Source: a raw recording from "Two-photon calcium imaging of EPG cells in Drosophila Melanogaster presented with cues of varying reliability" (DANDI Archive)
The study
The authors image EPG neurons, the head-direction (compass) cells of the Drosophila central complex, in head-fixed flies walking on an air-supported ball, with a visual stripe and/or wind as direction cues. They ask how cue reliability shapes the head-direction signal and how cues are combined and learned.

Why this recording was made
It is one of many and was not chosen for what it shows. An adult female (fly 64, 60D05/GCaMP7f) sees a bright stripe rotating in open loop, independent of her turns; its speed, direction and position are not in the file. Two-photon imaging covers the protocerebral bridge, which runs across the frame; each half maps the full circle of directions. GCaMP7f brightens with calcium. Top: fluorescence, mean of 12 planes. Bottom: rise above each pixel's 20th percentile in this clip, more smoothed; leftover brain movement also shows there. The clip lasts 0 to 29.88 s (138 frames, about 0.22 s apart, two volumes averaged per frame), with rigid in-plane motion correction and fixed contrast. Averaging planes loses depth. Heading on the ball is listed each second from 0 to 27 s. Scale is not recorded; the picture may be rotated or mirrored.

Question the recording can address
How is EPG activity distributed along the bridge over time, and does it relate to the fly's turning?

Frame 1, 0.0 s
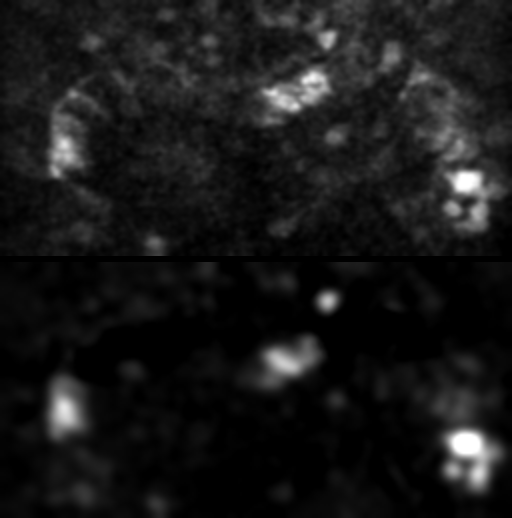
EPG neurons, the fly's compass cells, carry a heading estimate as a localized "bump" of activity. From other work, each EPG has its dendrites in a wedge of the ellipsoid body and sends an axon to one glomerulus of the protocerebral bridge, so a single ellipsoid-body bump is copied into both halves of the bridge (PMC5440168). Recurrent excitation and broad inhibition sustain the bump, turning signals from partner neurons shift it, and visual ring neurons anchor it to landmarks. Here the stripe moves independently of the fly's turns, so visual and self-motion cues can disagree, and the bump may follow either, both or neither.

The ring is already in a localized state: GCaMP7f calcium is high at the outer end of one half and in the innermost glomeruli of the other, while the stretches between are dim. This need not mean two headings. The innermost and outermost EPG glomeruli of each half represent neighbouring directions, so one bump sitting beside that seam should appear at opposite ends of the two halves. The bright rounded spots clustered beyond the remaining outer end, and the isolated one near the midline, lie off the bridge and are probably cell bodies rather than part of the bump. One frame cannot show whether the bump is moving or what drives it.

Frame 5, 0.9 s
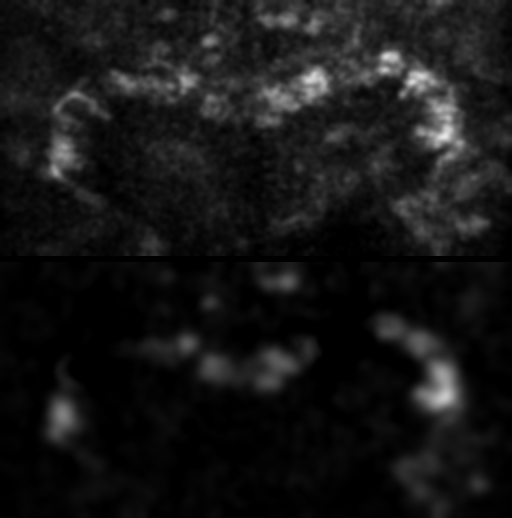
The compass bump is crossing the seam, and it travels in the same direction along both halves of the bridge, as expected for one ellipsoid-body bump copied twice. In one half, EPG activity rises at the outer end until about 0.7 s, then recruits glomeruli toward the midline by 0.9 s. In the other half, glomeruli just outside the midline light up while the far outer end dims, so activity there spreads outward from the midline. For a moment both ends of each half glow, which is what one bump spread over the seam should look like.

Probably, neighbouring EPGs are recruited while inhibition silences those left behind. GCaMP7f's slow decay would leave a trailing glow, so the wider pattern need not mean a wider bump. The fly turned about 54° on the ball during this first second, so a self-motion shift is as possible as a pull from the stripe.

The very bright rounded spots off the bridge vanished by 0.2 s, too fast for calcium decay, so they probably reflect a depth shift in the first volume.

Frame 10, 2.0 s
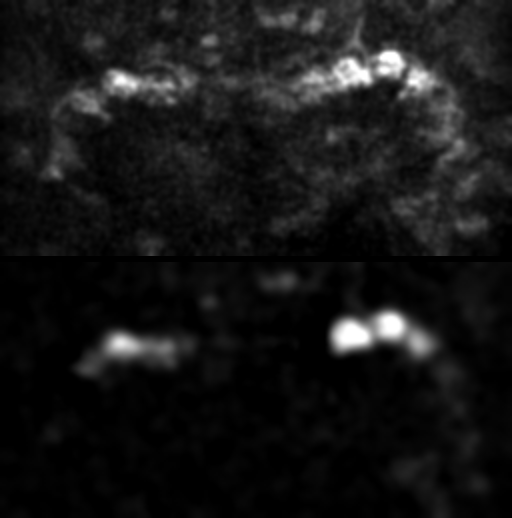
The compass bump has left the seam and settled into one compact patch per half of the bridge, which confirms that the earlier scattered activity was a single heading estimate split by the bridge's layout. Both copies kept travelling the same way. In one half, activity passed from the outer end to the middle glomeruli, while in the other it moved outward from near the midline, and the EPGs left behind had largely dimmed by 1.5 s.

Most of the travel was over by about 1.3 s. After that the bump only crept forward, with the leading glomeruli brightening and, in one half, the next one out faintly joining by 1.7–2.0 s.

The active glomeruli also became much brighter as the bump slowed. Probably the same EPGs now fire long enough for GCaMP7f calcium to build up, although stronger drive from the stripe or the fly's movement could contribute. One half is brighter, which could reflect expression or depth as easily as a turning signal.

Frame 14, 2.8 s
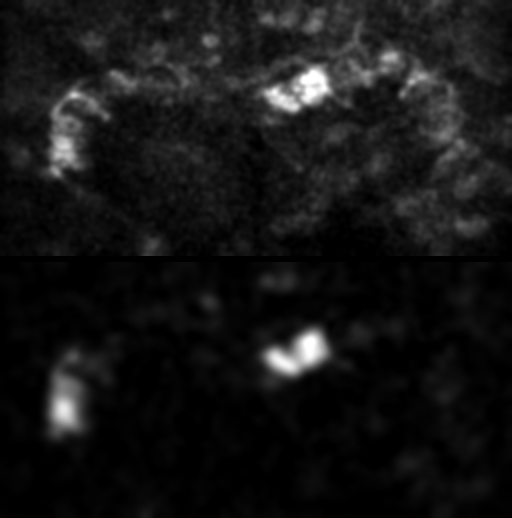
The compass bump keeps travelling the same way and has now gone almost once around the ring. Activity again moves toward the midline in one half, from the middle glomeruli to the innermost, and toward the outer end in the other, the same directions as in the first sweep. By 2.2 s the EPGs just ahead of the bump are recruited as the trailing ones dim; the handover is largely complete by 2.6 s, and by 2.8 s the position holds while the outer-end activity strengthens. The bump is beside the seam again, close to where it stood at 0.0 s.

The shift since 2.0 s is about two glomeruli, roughly 90° if each represents 45°. Activity passes through neighbours, favouring a rapid rotation over a jump. The bump looks wide in transit, then narrows as the trailing EPGs fade, supporting the idea of lingering GCaMP7f calcium. The fly turned about 58° one way over the first 2 s and then back by 30° in the next second, yet the bump did not change direction. Integrated turns alone therefore do not explain its path, and the rotating stripe becomes the likelier driver.

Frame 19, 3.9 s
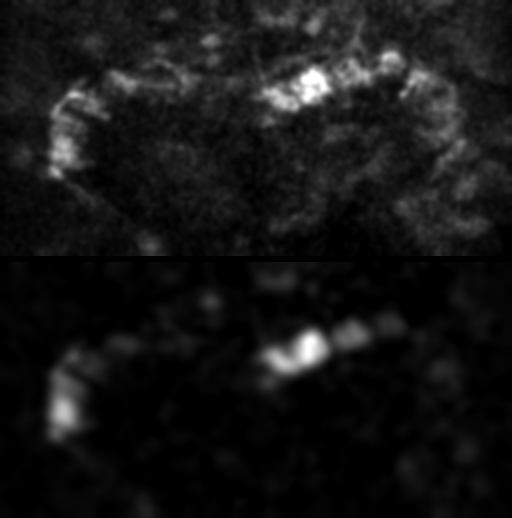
The compass bump stays beside the seam for most of this interval, then starts to slip backward, its first reversal. Until about 3.5 s it only creeps nearer the seam: in one half, EPG activity shifts to the glomerulus nearer the midline as its outer neighbour dims and the next one inward glows faintly. In the other half the outer end stays brightest.

By 3.9 s that outer neighbour has rebrightened, and two glomeruli beyond it have joined, progressively weaker with distance. The matching change in the other half is fainter, with the outer end dimming and activity spreading toward the midline. This is opposite to the first sweep, and the ends across the seam stay nearly dark, so the bump is backing away rather than passing through.

Recruiting several glomeruli within about 0.2 s suggests a fast rotation or a brief broadening of the bump. Because these EPGs had been quiet for about a second, their glow is new activity rather than lingering calcium. Whether the peak itself will follow is not yet clear. The fly was turning at only about 29° over this second, so a change in the visual input is a plausible cause.

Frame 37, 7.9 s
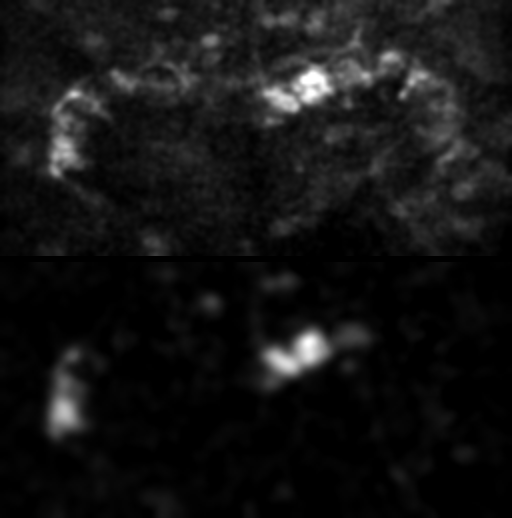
The compass bump runs backward by almost half the ring and then returns, without crossing the seam. By 4.6 s each half's activity is dimmer at its peak and spread across several EPG glomeruli. By 5.2 s it has re-formed as a compact bump in the middle glomeruli, and the EPGs beside the seam have gone quiet. The new glomeruli light in sequence away from the seam while the far ends stay almost dark, so this looks like a fast backward sweep. The bump then resumes its original direction: it steps through its neighbours from 5.9 s, is beside the seam again by 6.5 s, and edges closer to it by 7.2 s. Both halves shift together throughout.

The wide, dim stage fits EPGs being recruited while calcium lingers in those just left, blurred further by frame averaging, though brief competition between two headings could also broaden the bump.

The first cycle went through the seam and this one snapped back, yet both ended in the same middle glomeruli. The fly's heading differed by only about 4° between 4 and 5 s, too little to account for the shift, so a visual cue that reappears at a fixed direction is a better explanation. At 7.9 s the next glomerulus outward glows faintly, perhaps starting another departure.

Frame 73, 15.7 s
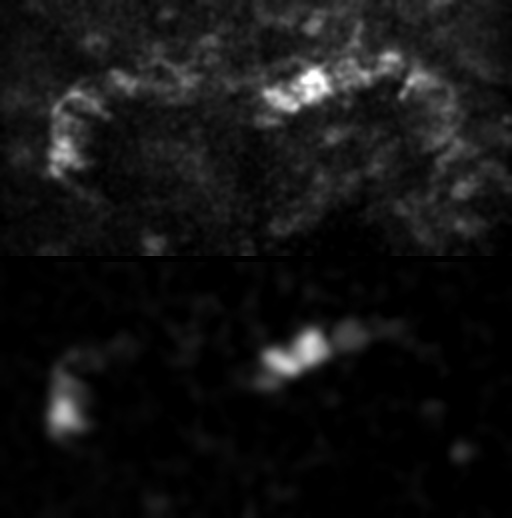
The compass bump is locked into a repeating loop. It rests beside the seam at 15.7 s almost exactly as at 7.9 s, with the same faint glow in the next glomerulus, so the heading code has neither drifted nor faded over two more cycles.

Both cycles are lopsided. The slow leg, from the middle glomeruli to the seam, is ordinary rotation through neighbouring EPGs (9.4 to 10.7 s and 12.6 to 14.8 s). The fast leg is a relocation with mixed signs. At 8.7–8.9 s the EPGs across the seam light up as the old patch fades, but the middle glomeruli rise almost at the same time. Near 12.0 s the bump first edges backward by a glomerulus, then retreats as the far outer end glows. At 12.4 s dim activity spreads around most of the ring, and at 12.6 s the bump is compact again, well past the seam. The old and new headings probably compete, so part of the move is a hop.

Bursts in the middle glomeruli near 5.3, 9.4 and 13.2 s give a period of about 3.9 s. Between 8 and 16 s the fly swung from side to side with a net turn near 83°, far less than two laps. The regular cycle therefore favours the rotating stripe over integrated turns, though its position is not recorded.

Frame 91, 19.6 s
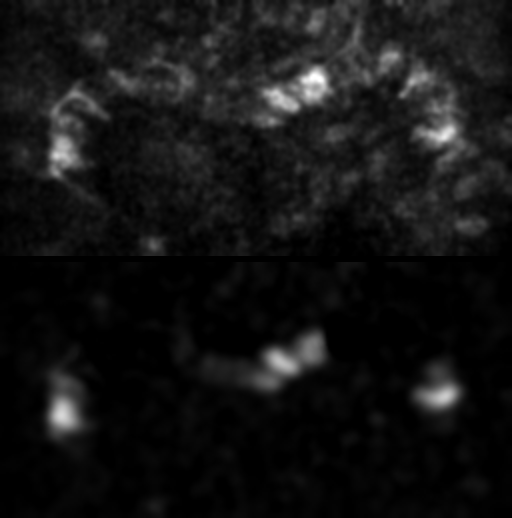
The compass bump goes around the ring in one direction again, through the seam. At 16.4 s the EPG signal by the seam weakens in both halves, while one half lights at its outer end, across the seam, and that outer end becomes the brightest spot by 16.6–16.8 s. Middle glomeruli rise at nearly the same time, so this crossing may still include a partial jump. By 17.0 s the bump has re-formed in the middle glomeruli, with the outer end still glowing behind it. It then steps through neighbouring EPGs back to the seam by 19.0 s. At 19.6 s it straddles the seam: the outer end lights strongly in that half, matched by a faint glow inside the midline in the other, while the middle glomeruli stay dark. This time the bump appears to be sliding across.

The middle glomeruli peak near 13.2 and 17.3 s, so a lap takes about 4 s. A steadily rotating stripe would explain this, with the uneven speed perhaps reflecting weak visual drive over part of the circle. The fly turned about 38° between 16 and 17 s and back again by 19 s, ending almost where it began while the bump made about a full lap, so steady turning is not the cause.

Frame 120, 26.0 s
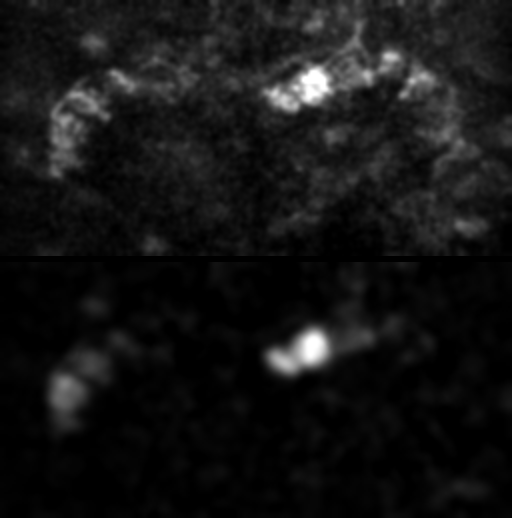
The EPG compass keeps lapping the ring about every 4 s, with no obvious fading: activity at 26.0 s nearly matches 22.0 s. Through a full lap the bump advances toward the midline in one half and toward the outer end in the other, about 90°/s on average. The crossing from 19.6 to 20.7 s is the smoothest since the first. The outer end stays lit until 20.1 s with the middle glomeruli still dark, then activity spreads inward along that half and outward from the midline in the other, as rotation through neighbours predicts.

The next crossing is less clean. The bump barely advances beside the seam from 22.5 to 23.3 s. At 23.6 s that old patch persists while EPGs across the seam and, more faintly, middle glomeruli light together. By 24.0 s the old patch has nearly gone and dimmer activity spans several glomeruli; by 24.4 s it is compact and brighter again, then steps along its neighbours.

This crossing may therefore combine rotation with a partial hop. Probably the stripe passes where visual input is weak or absent, the recurrent network holds its last heading, and returning input recruits EPGs farther ahead. Lingering calcium exaggerates the overlap. The fly's heading changed by only about 8° overall between 20 and 26 s while the bump made about 1.7 laps, which favours stripe tracking over path integration.

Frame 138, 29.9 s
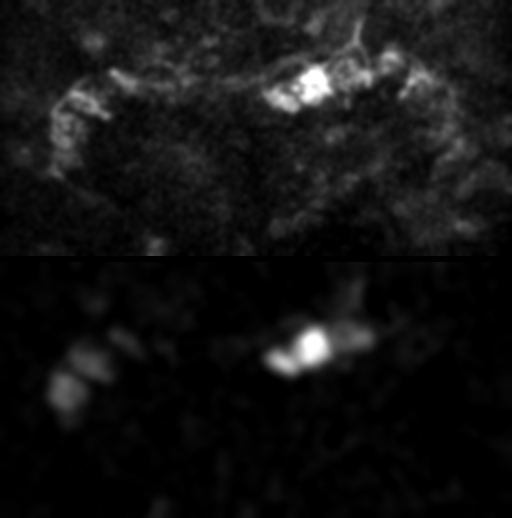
The EPG compass completes one more cycle of about 4 s, and its state at 29.9 s nearly matches 26.0 and 22.0 s. The bump edges closer to the seam by 26.6 s and lingers through 27.3 s. It re-forms brightly in the middle glomeruli of both halves by 28.6 s, then steps back beside the seam.

This cycle is not a lap. From 27.5 s the EPGs behind the bump rebrighten in order, first the next glomerulus outward and then the ones beyond it, while the far end across the seam, faintly lit at 27.3 s, fades instead of growing. At 27.9 s activity is dim and continuous between the seam-side and middle glomeruli, and by 28.1 s the peak has reached the middle. A fast backward sweep, like the one near 4–5 s, is the simplest reading, perhaps mixed with a hop.

The slow leg, by contrast, repeats reliably as rotation through neighbouring EPGs. Probably the periodic stripe pulls the bump along where it is visible, and the recurrent network holds the heading near the seam until new input recaptures it from whichever side wins. The heading list ends at 27 s, so this last relocation cannot be compared with the fly's turning.

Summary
EPG neurons hold one heading estimate as a bump of activity around the ellipsoid body, and their axons copy it into both halves of the protocerebral bridge (PMC5440168). From other work, recurrent excitation and inhibition sustain the bump, while visual and turning inputs move it. Here the two copies moved together throughout. The bump began beside the seam of the directional map (0.0 s), crossed it, reached the middle glomeruli by 2.0 s, and came back beside the seam by 2.8 s still moving the same way.

The middle glomeruli fire eight bursts, centred near 1.6, 5.3, 9.4, 13.2, 17.3, 21.0, 24.8 and 28.7 s, about 3.9 s apart. In each cycle the bump steps smoothly from there to beside the seam, lingers, then relocates quickly. Six relocations light EPGs across the seam: those near 1 and 20 s look like continuous rotation, while those near 8.7, 12.4, 16.6 and 23.8 s mix it with a hop. Two, at 3.9–5.0 s and 27.3–28.1 s, run backward without crossing. The bump thus makes five to six laps in one direction, interrupted by two snap-backs.

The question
EPG activity usually forms one compact bump per half covering a few glomeruli, and both shift the same way. It broadens and dims during several relocations, and at 12.4 s spreads around most of the ring.

Its relation to turning can be partly answered. The bump does not integrate the fly's turns: heading changed by 113° in 27 s and never completed a turn, while the bump made five to six laps. In a second recording of this fly the bump cycles at nearly the same period in the opposite direction, and continues while the fly's heading stays almost still for about 5 s. The stripe therefore probably drives the cycle. Yet turning is not unrelated. The fly's turning velocity swings by about ±27°/s with the same 4 s period. The fly turns one way at about 32°/s as the bump steps to the seam, and on average the opposite way, more weakly, before each new burst. This could be a visual response to the moving stripe, since flies often turn with rotating patterns (PMC10522332). With heading sampled once a second and no stripe position, cause and lag stay open.

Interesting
1. The bump dwells beside the seam, then relocates fast. Visual drive may be weak over part of the circle, leaving the network to hold its last heading; in other rigs, stripes cross a gap behind the fly (PMC5328262). The uneven speed is well supported; the cause is a guess. Test: align bump phase with stripe position, vary rotation speed, or silence visual ring neurons.

2. The same dwell ends in different ways: through the seam, by a mixed hop, or backward. This is what a ring might do when a cue reappears nearly opposite the held heading and either route is short. My confidence is good that routes differ and moderate about hopping, because calcium decay and frame averaging blur transits. Test: faster ellipsoid-body imaging, with models of rotation and hopping that include GCaMP7f kinetics.

3. The balance between halves varies, but more than half of that variation follows bump position, as expected if glomeruli differ in depth or expression, and the brightest ones reach the display limit. My confidence in a turn-related cause is low. Test: compare the ratio at matched bump positions with turning, using unclipped data and a calcium-independent reference fluorophore.

